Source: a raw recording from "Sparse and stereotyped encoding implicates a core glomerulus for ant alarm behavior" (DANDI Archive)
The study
The authors image the antennal lobe, the brain's first smell centre, in living clonal raider ants (Ooceraea biroi) by two-photon microscopy. They ask how alarm pheromones and general odorants are represented across its glomeruli, and how alike this is between individuals.

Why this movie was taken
It is one of many trials in the general odorant set, with the same ant tested on several odours and more than once on this one. A 55-day-old transgenic worker expresses GCaMP6s (brighter when calcium rises) in olfactory sensory neurons, whose axons end in the glomeruli. Ethylpyrazine (48%) is given from 2.3 to 7.3 s. Right antennal lobe; up is lateral, right is anterior, though the picture may be rotated or mirrored. Left: fluorescence, dim planes brightened. Right: rise over the first two volumes, black 0% or less to white +298%; falls are not shown, and movement or depth drift can cause speckle, patches or bright edges. There are 40 volumes, about 1.2 s apart, from 0 to 47.18 s; 0.385 µm per pixel. Each frame is a maximum projection of 8 of 33 planes (35-140 µm deep, 15 µm apart), so depth is lost and structures between planes may be missed. Sideways shifts were corrected; bleaching was not.

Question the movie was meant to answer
Does calcium in the sensory axons change around the odour, and if so where, when and for how long?

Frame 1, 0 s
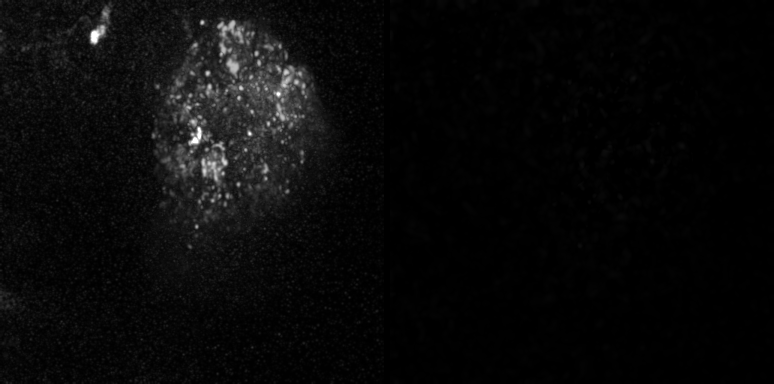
The right antennal lobe is at rest, its sensory axons holding only baseline calcium 2.3 s before ethylpyrazine arrives. Olfactory sensory neurons have their cell bodies in the antenna and send axons through the antennal nerve into this lobe, where they end in glomeruli. In insects generally, neurons carrying the same odorant receptor tend to converge on one glomerulus, and clonal raider ants have roughly 500 of them. When odour opens receptor channels, spikes travel to the axon terminals, voltage-gated calcium channels open, transmitter is released onto local and projection neurons, and GCaMP6s brightens. Because the sensor is in the sensory axons, it reports the input to the lobe rather than its output.

The lobe's resting fluorescence is uneven, with many small bright spots and a few larger clumps over a dim background. The spots are probably axon varicosities or sensor-rich accumulations, so their brightness reflects expression as well as calcium and does not by itself mean activity. The rise map is almost black across the lobe, as it must be when this volume is part of its own baseline. The trial now asks whether ethylpyrazine recruits a few glomeruli or many, and how long their calcium stays raised.

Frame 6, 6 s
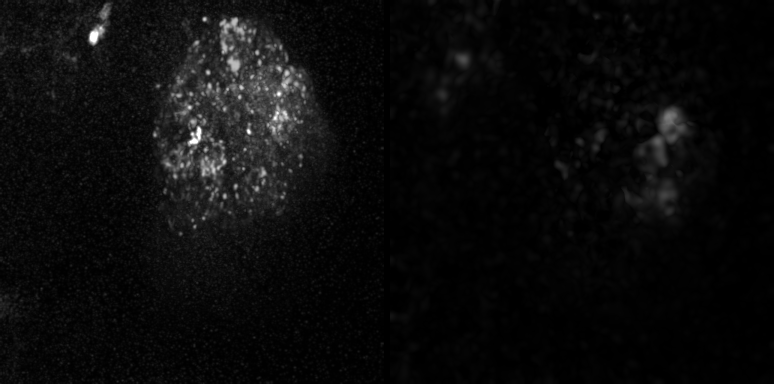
Ethylpyrazine is now driving calcium into sensory axon terminals in a small anterior part of the lobe, while most of the lobe shows no clear rise. The terminals stay near baseline through 4 s; one rounded patch, with a dimmer centre, rises by about 25% at 5 s and about 80% by 6 s. The resting fluorescence brightens at the same anterior site, supporting real calcium entry. This patch is probably a glomerulus whose receptors bind the odour, though the projection could merge several at different depths. The lag after 2.3 s probably combines odour travel to the antenna with GCaMP6s rise time.

A neighbour touching the patch and a weaker patch medial to it also appear at 6 s. Between 5 and 6 s, however, the resting varicosities shift across the lateral and medial lobe, so these two could be displaced tissue, and the fine curved speckles elsewhere fit the same movement. Outside the lobe, posterior and lateral, a weak patch has already risen by 4 s and then holds. It could be another sensor-expressing structure or tissue movement, so I would not count it as glomerular input.

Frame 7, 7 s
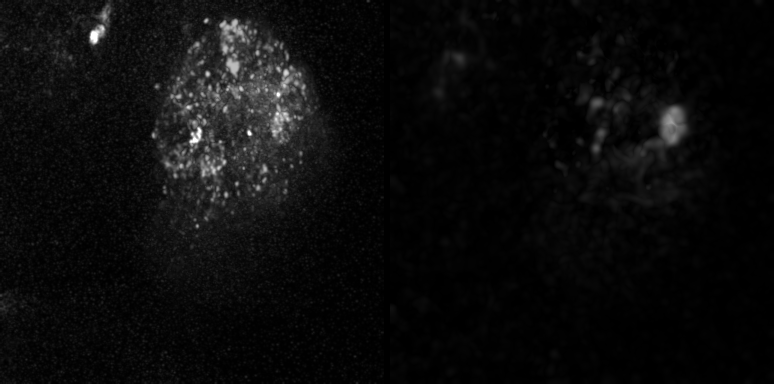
Calcium is still rising in sensory axons of the main anterior patch as the ethylpyrazine pulse ends, from about 80% above baseline at 6 s to about 110%. The patch stays in place and is more evenly filled, as expected if its receptor neurons are still firing and GCaMP6s is still accumulating calcium-bound signal. Its steady growth makes it the best candidate for a true odour-driven glomerulus, or two closely packed ones, since a faint seam crosses it.

The touching neighbour has weakened by about a third, to a faint band, and the more medial patch is nearly gone. That is fast for GCaMP6s, which usually decays over a second or more, and the odour is still on. The resting spots in the medial lobe have also rearranged, so the tissue probably shifted in depth. The medial patch was therefore probably movement; the neighbour could still be real input.

Small spots in the middle of the lobe and weak patches lateral and medial to them have begun to rise, so broader recruitment may start before the pulse ends. With this movement, some could instead be displaced bright varicosities.

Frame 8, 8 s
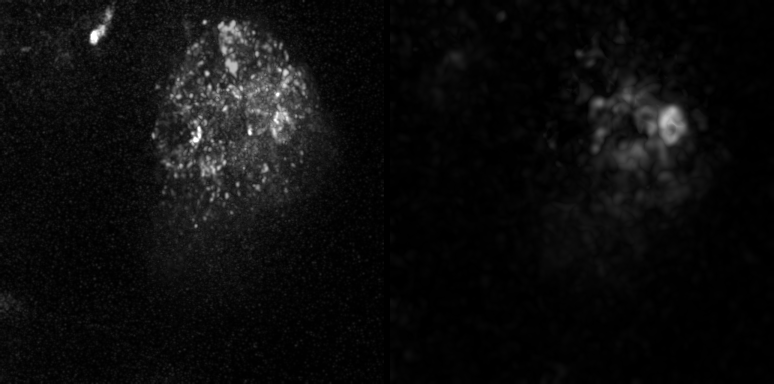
About a second after ethylpyrazine was switched off, calcium in sensory axons of the main anterior patch is still climbing, to about 145% above baseline, and weaker rises have strengthened around it. The main terminals have therefore not begun to recover. Odour lingering at the antenna, continued receptor firing and slow GCaMP6s accumulation could each drive this. The dim core present since the first rise is plain again, perhaps because terminals are denser around a glomerulus's edge.

The weaker rises include a ring-like patch just posterior to the main one and a broader medial patch, each a little over half of what they reach by 10 to 11 s in nearby parts of the cluster's course. The surrounding fluorescence also becomes hazier in the anterior lobe, which fits calcium entering additional terminals, perhaps with less sensitive receptors. Resting varicosities keep their arrangement from 7 to 8 s, so a depth shift is a weaker explanation. The mid-lobe spots seen at 7 s persist in place and brighten. Because several of these sites began to rise by 7 s, their growth after the valve closes probably continues a slow response to the pulse.

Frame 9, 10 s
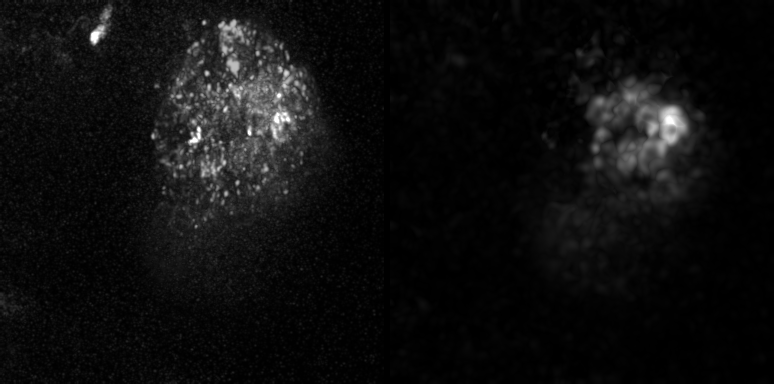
Calcium is still building in the sensory axons more than two seconds after ethylpyrazine was switched off, and the response now spans much of the lobe's anterior half. The main anterior terminals have brightened further, to nearly 200% above baseline, most at their centre just lateral to the dim core, so they have not begun to recover. Around them, the weak patches seen at 8 s have strengthened in place into a cluster of rounded, glomerulus-sized units bordering a quieter middle.

Because the resting spots barely moved while these units grew together, real recruitment is now more convincing than depth drift. The mid-lobe spots that first rose by 7 s have grown into this cluster, so some are probably real input. Lingering odour at the antenna, perhaps reaching less sensitive receptors at this high dose, is a likely cause, but slow-firing neurons would look similar. The posterior lobe remains mostly silent. A faint medial haze could be deeper terminals or scattered light.

The patch outside the lobe has meanwhile lost about two-thirds of its signal. It rose before the glomeruli and fell while they climbed, so it does not share their input.

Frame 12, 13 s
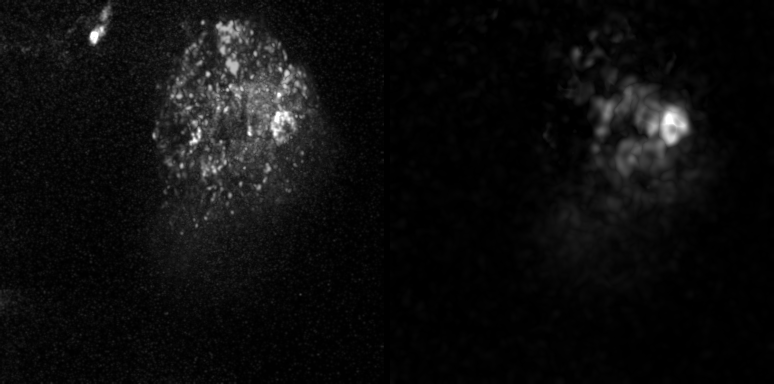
Sensory inputs to the lobe are now separating: the weaker glomeruli have begun to lose calcium, while the main anterior terminals are at their highest level so far almost six seconds after ethylpyrazine ended. The surrounding cluster peaks around 11 s, just under four seconds after the pulse, then fades in place. By 13 s its lateral, posterior and medial parts have each lost about a quarter of their peak, and the faint medial haze falls alongside. The main patch keeps its dim core and bright rim, and its resting fluorescence is also fuller.

GCaMP6s decay alone is now an unlikely explanation for the main patch, so its receptor neurons are probably still firing. One possibility is that odour is clearing from the antenna, dropping below threshold for less sensitive receptors first. Differences in adaptation, or presynaptic inhibition by local neurons, could produce the same split.

One clump in the posterior lobe, the brightest at rest, is now about a quarter dimmer than before the odour. The rise map cannot show such a fall, which could be reduced firing, but a shift in depth would look similar. Small irregular spots in the posterolateral lobe have strengthened slightly; their ragged shapes fit tissue drift at least as well as new input.

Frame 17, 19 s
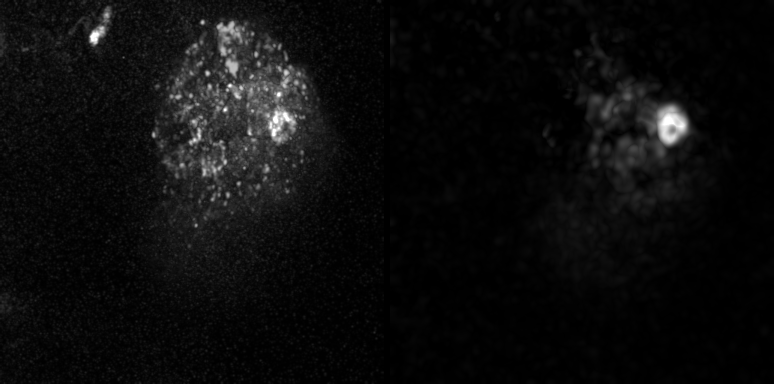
Sensory input to the lobe is becoming dominated by one site: the main anterior terminals still gain calcium almost 12 s after ethylpyrazine ended, while the surrounding glomeruli slowly lose theirs. The cluster holds its 13 s level until about 15 s, then fades in place to roughly half its peak at 19 s, with its units still recognisable. The main patch instead fills out into a more complete ring, so depth drift or bleaching alone cannot explain the cluster's decline.

Receptor neurons feeding the main patch are probably still firing, perhaps because their receptors respond to traces of odour left at the antenna; slow receptor deactivation or slow calcium clearance could also contribute. The dim core has stayed in place since the first rise, which makes drift a weaker explanation for it. In honeybees, sensory axons end mainly in the outer layer of each glomerulus, and the same arrangement would give a ring here.

The posterolateral spots fade along with the cluster, so weak input there is somewhat more plausible than I allowed at 13 s, though drift remains possible. The bright posterior clump is now about 40% below its resting level, far more than the few per cent lost by unresponsive tissue, so bleaching alone is unlikely; falling calcium and a local depth shift both remain possible.

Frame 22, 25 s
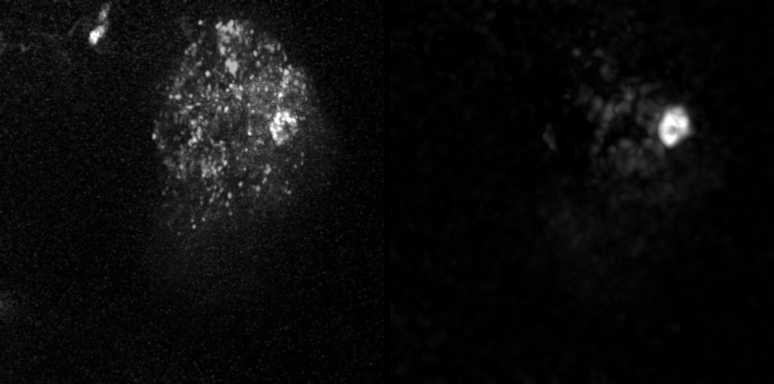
Sensory terminals in the main anterior patch still hold high calcium nearly 18 s after ethylpyrazine ended, with no clear recovery. Their rise keeps the same site and ring-like form at a plateau of roughly 225% above baseline, and the small differences in the core are no larger than the flicker between volumes. Parts of the ring are near the top of the map's scale, so a modest decline there could go unseen, but the resting-fluorescence view, mostly below its own ceiling, shows no decline either.

The surrounding glomeruli lose calcium only slowly: their units remain recognisable in place at a little over a third of their peak by 25 s, while the diffuse medial haze fades further. Input is thus one dominant site with a weak, lingering surround.

This long tail far outlasts normal GCaMP6s decay, so continued firing is still likely, probably from odour retained at the antenna or receptors that deactivate slowly. Impaired calcium clearance in the strongest terminals remains possible. A thin sliver at the lobe's posterior edge looks more like movement than input.

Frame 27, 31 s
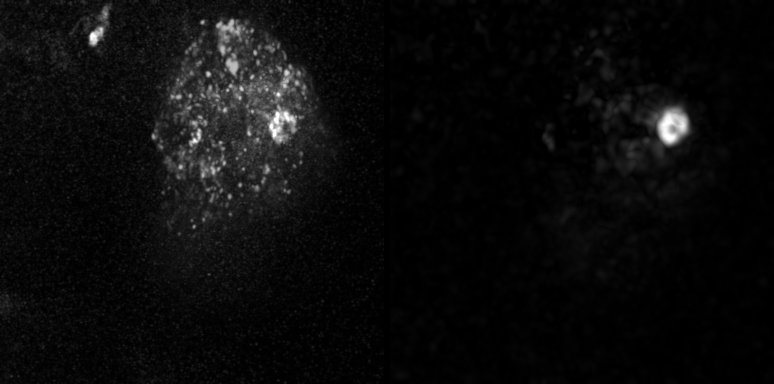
Sensory terminals in the main anterior patch may be starting to recover, about 24 s after ethylpyrazine ended, though their calcium is still high. From 29 s the parts inside the ring look slightly less saturated than at 25 to 28 s, so the core and a second, fainter gap on its anterior-lateral side stand out more. The change is small and the map is near its ceiling here, so I take it as a hint of falling calcium. Bleaching could add to it.

The surrounding glomeruli hold their weak signal, about a third of their peak, until about 28 s, then drop to about a quarter, while the medial haze falls to just under a third of its own peak. Both groups dimming together fits odour finally clearing from the antenna, with the less responsive inputs closest to baseline; a shared loss of sensor brightness would look similar. The resting varicosities stay in place, so depth drift is a weaker explanation. The posterior sliver does not follow this decline, which further argues against it being odour input.

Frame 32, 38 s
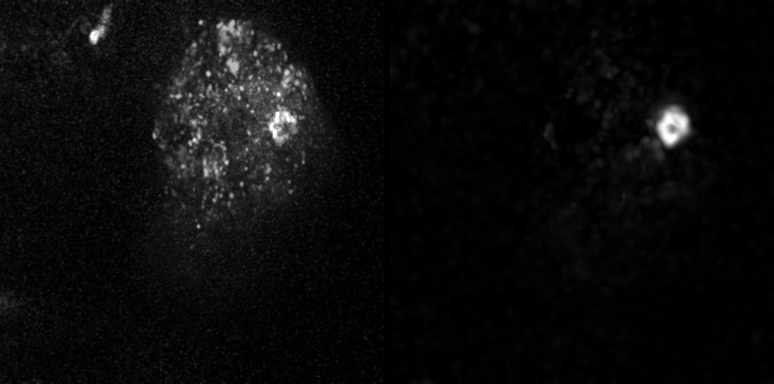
Sensory terminals in the main anterior patch still hold high calcium about 30 s after ethylpyrazine ended, so the recovery I suspected at 31 s is not confirmed. The rise in the ring dips and returns between volumes and is as strong at 38 s as at 31 s, with its core in the same place.

The surrounding glomeruli move closer to baseline, especially those posterior to the ring. One small unit touching its medial side stays faintly raised, so it may share some of the prolonged drive. This widening contrast argues against bleaching alone and fits continued firing of the most responsive receptor neurons, though slow calcium clearance remains possible.

Resting varicosities in the posteromedial lobe rearrange between 33 and 34 s without a matching rise, probably because the tissue shifted slightly. The posterior sliver dims at the same step, supporting movement as its source; the shift may also have contributed to the surround's fading.

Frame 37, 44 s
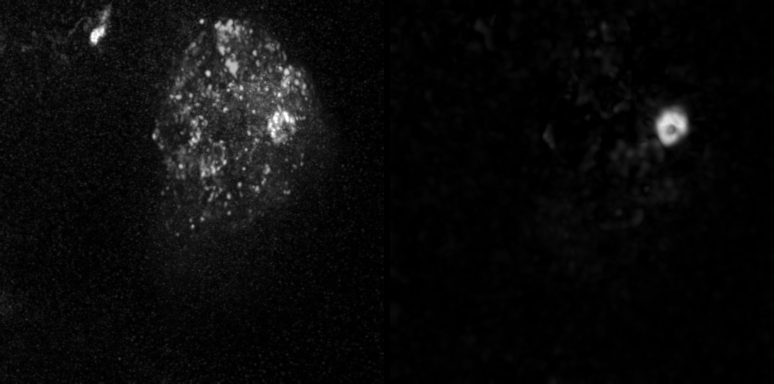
The main anterior terminals still hold high calcium more than 36 s after ethylpyrazine ended, but they have dimmed slightly. Their ring keeps its site and dim core and stays about as strong until 42 s, then falls by about a tenth at 44 s. The resting varicosities shift laterally a volume earlier, between 41 and 42 s, but barely move as the ring dims, so a tissue shift is not the obvious cause. Falling calcium is somewhat more plausible, although one volume cannot prove recovery and a small change in depth within the ring would look similar. The posterior sliver stays raised and a faint curved fragment appears in the medial lobe without growing into a glomerulus-shaped rise.

The surrounding glomeruli are now close to baseline, with only faint traces posterior and medial to the ring. The small unit touching its medial side remains weakly raised; only a bright spot beside it comes and goes between volumes. It may share some of the prolonged drive, though far more weakly.

Strong sustained input is thus convincing at only one site. Odour retained at the antenna or slowly deactivating receptors probably keep these neurons firing, but sensory-axon calcium alone cannot separate either from slow calcium clearance.

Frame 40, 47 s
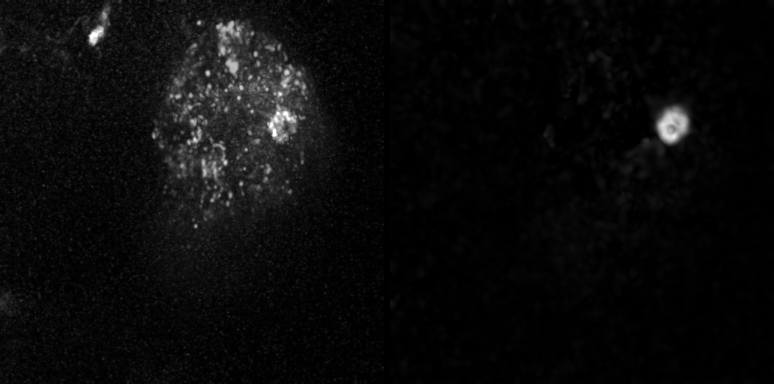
The main anterior terminals still hold high calcium as the recording ends, almost 40 s after ethylpyrazine was switched off, so this trial never captures their full recovery. Their ring and dim core stay in place and about as strong as at 44 s, roughly a tenth below the level held from 31 to 42 s. Unresponsive tissue loses only a few per cent over the second half of the trial, so bleaching explains part of this and slowly falling calcium may explain the rest. The fainter gap on the anterior-lateral side is visible again at 46 and 47 s but has come and gone before, so it says little about recovery. The varicosities shift clearly between 45 and 46 s, which limits how finely these last volumes can be compared.

The surrounding glomeruli are essentially at baseline, apart from a weak trace in the small unit on the ring's medial side.

Across the trial, ethylpyrazine drove one dominant input, probably one glomerulus or two packed together, from about 5 s to the end, plus a weaker anterior surround that began by 7 s, peaked around 11 s and faded over the following half minute. Prolonged receptor firing remains the likeliest cause of the tail, but slow calcium clearance is not excluded.

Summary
Olfactory sensory neurons carry odour signals from the antenna to glomeruli. When their spikes reach the axon terminals, calcium enters, releases transmitter and brightens GCaMP6s. The axons rest at baseline until about 4 s. Calcium then rises in one rounded anterior site at 5 s and strongly by 6 s, while ethylpyrazine is still on. Weaker rises posterior, lateral and medial to it begin by about 7 s, build after the odour ends at 7.3 s and peak around 11 s. They are at about half their peak by 19 s, a quarter by 31 s and near baseline by 44 to 47 s. The main site, a ring around a dim core, plateaus at roughly 225% above baseline from about 18 to 28 s and is still near 195% at the end. That small loss could be early recovery, bleaching or a small tissue shift. Receptor neurons feeding the main site probably keep firing after the pulse, perhaps because odour stays at the antenna, while less sensitive inputs drop out first. Slow calcium clearance is the main alternative.

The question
Yes: calcium rises in the sensory axons soon after ethylpyrazine onset, mainly at one anterior site that is probably one glomerulus or two packed together. The rise is absent at 0 s, clear by 6 to 8 s, and still high at 19, 31 and 47 s, with matching brightening in the fluorescence. A weaker anterior surround is clear by 8 s, much reduced by 31 s and nearly gone at 47 s. In a second ethylpyrazine trial on the same ant, one site in the same part of the lobe also stays high to the end, so the persistence is repeatable. The movie answers clearly whether, and when the main rise begins. It answers where and how long only partly: projection hides depth, movement around 6 s blurs the first surround signals, the recording ends before recovery, falls are not shown in the rise map, and there is no blank-air trial here.

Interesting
1. The main terminals hold high calcium almost 40 s after the odour. This could mean trapped odour, slowly deactivating receptors or slow calcium clearance. In fruit flies, some odorants keep one receptor type firing for minutes after a brief pulse, resembling responses reported for certain pyrazines (PMC4735300). After 3-hexanone in the same ant, the strongest site falls to about a third of its peak by the end, which argues against uniformly failed clearance, although it is probably not the same glomerulus. I am confident of the persistence, not the cause. Measuring the odour with a photoionisation detector, lowering the dose, and recording from antennal sensilla would separate these.

2. The active site has a dim core that keeps its place from the first rise, and a second faint gap that comes and goes from about 15 s. Sensory axons may fill a glomerulus's outer layer, or two glomeruli may adjoin. I am fairly sure the core is real. Finer depth sampling, then staining sensory axons and projection neurons in the same brain, would test it.

3. The surround peaks after the odour ends and fades long before the main site. Receptor sensitivity or presynaptic inhibition could set this order; in flies, GABA receptors on sensory terminals sharpen responses that outlast a pulse (PMC4994068). I am fairly sure of the order, less of each unit's identity. Concentration series and GABA-receptor blockers, with blank-air trials, would help.

4. One posterior clump, the brightest at rest, dims by about 40% between roughly 8 and 19 s and stays low, far more than unresponsive tissue. It could be reduced firing or a local depth shift. Tracking it through the full depth stack, with blank-air trials, would tell.

